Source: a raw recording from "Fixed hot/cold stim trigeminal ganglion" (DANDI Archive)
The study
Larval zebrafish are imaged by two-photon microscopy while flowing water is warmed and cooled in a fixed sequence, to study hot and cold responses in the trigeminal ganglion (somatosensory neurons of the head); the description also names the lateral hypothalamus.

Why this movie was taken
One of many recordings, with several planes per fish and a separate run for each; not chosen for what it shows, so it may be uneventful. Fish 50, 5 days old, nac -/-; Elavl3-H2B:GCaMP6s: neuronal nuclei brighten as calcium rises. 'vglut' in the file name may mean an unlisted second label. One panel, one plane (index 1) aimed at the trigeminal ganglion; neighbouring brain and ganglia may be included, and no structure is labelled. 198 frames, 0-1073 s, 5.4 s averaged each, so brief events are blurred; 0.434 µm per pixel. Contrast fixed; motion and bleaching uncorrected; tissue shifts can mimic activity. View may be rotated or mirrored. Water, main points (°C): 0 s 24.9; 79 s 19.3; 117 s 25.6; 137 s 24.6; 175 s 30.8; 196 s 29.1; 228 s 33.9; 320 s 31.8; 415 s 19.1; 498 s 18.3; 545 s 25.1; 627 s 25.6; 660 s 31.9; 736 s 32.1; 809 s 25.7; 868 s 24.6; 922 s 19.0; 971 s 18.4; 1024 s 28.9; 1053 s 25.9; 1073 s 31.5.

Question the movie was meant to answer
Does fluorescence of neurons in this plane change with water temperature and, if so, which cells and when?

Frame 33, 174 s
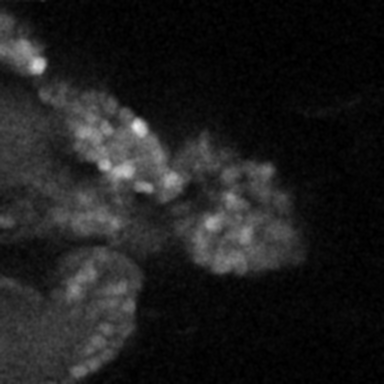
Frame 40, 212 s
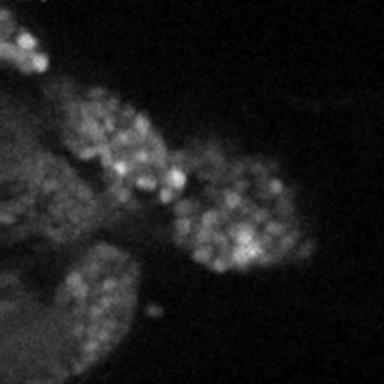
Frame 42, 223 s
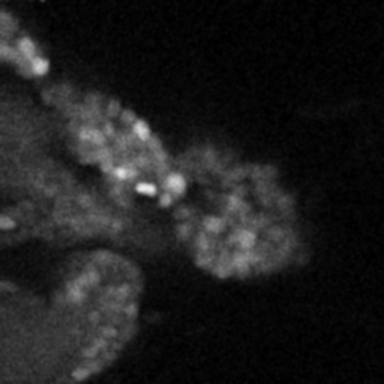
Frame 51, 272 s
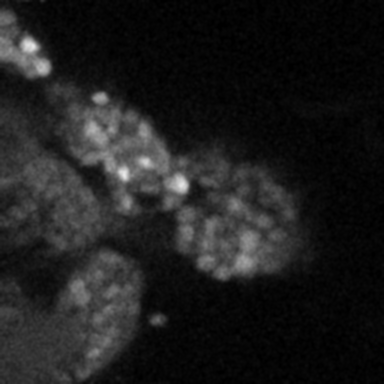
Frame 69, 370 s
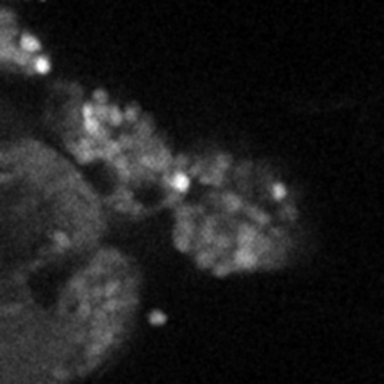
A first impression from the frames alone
Possible sustained warm-tracking neurons beside the intermittent warm candidate. Frames: one or two compact nuclei here are clearly bright at 174-180, 212-332 and 664-763 s, mostly in water near 29-34 °C, including long warm holds. In comparable deeper planes near 25 °C (114-120, 545-610 s) the same edge is only moderate or weak. Note 3 called these neighbours warm candidates but they were not followed up. Inference: a tonic signal beside an intermittent one would suggest sustained and phasic warm coding in adjacent sensory neurons. Caveats: the edge is only weak to moderate at 1008-1040 s, near 26-29 °C, and in shallow planes the cells are lost, so focus is not excluded.

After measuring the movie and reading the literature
One nucleus glows throughout warm water holds
In one fish larva, one nerve-cell nucleus of about 200 measured stayed roughly 1.5 to 2 times brighter through three warm-water periods than in 25 °C water, even after allowing for focus, while the nucleus about 4 µm away did not brighten.

What this movie cannot show comes first. Nothing is labelled, there is no structural colour and no behaviour record, and the warm steps are few and fixed in order. Whether the cell is a trigeminal thermosensor, and whether warmth drives it directly, is untested.

The question was whether nuclei on the brain-facing edge of the loose group carry a steady warm signal or merely come into focus when the water warms. Both happen, in different cells. A depth index built without the loose group follows temperature at about |r| 0.7, but the deep plane was also visited at 25 °C. Registered averages split the bright edge into N1, N2a and N2b, the last about 4 µm from N2a.

N2a, 1 of the 3, is brighter in 3 of 3 warm periods at matched depth: about 168-193 units against 115-132 at 25 °C, while N2b hardly changes. It rises in 38 of 38 matched pairs, mean ratio 1.71, first of 184 nuclei, and was the only one of 202 to pass a second pipeline. These pairs share 14 neutral frames, so the real sample is three warm periods. Tighter matching leaves 14 of 14 pairs at 1.53; the five tightest, all from the first warm period, give 1.29. The two 25 °C periods differ by only 5%. Focus may therefore inflate the size but is unlikely to create the effect.

Is it steady? N2a's frame-to-frame log variation is 0.049 in warm holds and 0.045 at 25 °C. The elongated nucleus varies more (0.26), but nearly as much at 25 °C (0.21), so its flicker is not a warm-specific contrast. Averaging to 5.4 s and a slow nuclear sensor could turn bursts into a plateau; averaging and projection could not brighten N2a alone in three separate periods.

Does it track temperature? Only loosely. Matched ratios at 28-30 °C run from 1.12 to 1.60 by epoch, and it did not fall when water cooled to 26.9 °C near the end. In the second hold it climbed at constant 32 °C, but not clearly in the first. Lag, build-up and residual focus remain possible.

Elsewhere the screen finds passing nuclei in 2 of 5 movies: two in fish 60, and one edge cell in fish 53. One of fish 60's saturates and the other is strong in one hold only. Steadiness is thus not shown to repeat.

The record reports no result and no paper was found. The nearest paper opened shows zebrafish trigeminal neurons answering noxious heat; sustained warm firing is described in mammalian afferents. What remains is one depth-checked example of a known kind. The idea of sustained and phasic coding in adjacent cells is suggestive only.

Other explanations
1. Temperature-driven focus shift. Explains N2b, the rim cell and probably part of N1; for N2a it would have to spare N2b 4 µm away. Residual mismatch may inflate the size (1.29 to 1.77 depending on matching). About 7%.
2. Direct heat effect on indicator or optics: neighbours N2b 0.98 and rim 0.87 do not rise. About 2%.
3. Heat-evoked movement or arousal driving the neuron: not testable, no behaviour. About 10-15%.
4. Frequent bursts smoothed by slow nuclear GCaMP6s and 5.4 s averaging: not excluded, cannot be tested in the averaged movie. About 25-30% for 'tonic' being wrong at spike level or finer.
5. Slow build-up or lag rather than level tracking: depth-regressed log slope +0.35±0.08 per min at 664-736 s (N2b 0.05±0.09), but 0.11±0.06 at 217-320 s and -0.09±0.06 at 254-320 s; the epoch differences in a check fit lag or build-up. Unresolved, depth drifted during the rise.

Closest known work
Nearest opened: PMC12633415 (opened by keyword passages): GCaMP6s in trpa1b+ trigeminal neurons of zebrafish larvae, variable responses to noxious heat (37 °C, 2 min). Same kind of animal and method; differs in hotter stimulus, and the passages read give no comparison of sustained and intermittent responses at 28-34 °C.
PMC10071644 (opened by passages): more zebrafish trigeminal neurons photoconvert at 37.5 than 28.5 °C; endpoint count, no time course.
PMC9946826 (opened by passages): mouse cortex; states that afferent recordings show transient cool and longer-latency sustained cool and warm firing, and reports sustained cortical warm responses. Same principle, other animal and site.
Haesemeyer and colleagues' larval zebrafish heat-circuit work is recalled as probably nearer but could not be found or opened; a lead only.
Left as new: one cell's depth-checked time course at 28-34 °C in this dataset. No new principle.

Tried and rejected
One right-hand nucleus: rejected, it splits into N2a and N2b.
Bleed-through from N2b: rejected, N2b does not rise.
N1 as a second sustained cell: not accepted; median 1.28 but only 33 of 38 pairs up and 1.08-1.11 against the early 25 °C baseline.
Saturation making N2a's plateau: rejected, 3 frames; not rejected for fish 60's first nucleus, 29 frames.
Log flicker as proof that the elongated nucleus bursts only in the warm: withdrawn, 0.21 at 25 °C against 0.26 warm.
A clean temperature threshold for N2a: withdrawn, values at 28-30 °C differ by epoch.
Nuclei near (145,163) and (126,203) also look warm-bright, median or mean 1.2-1.5, with weaker shift tests (p 0.02, 0.05).

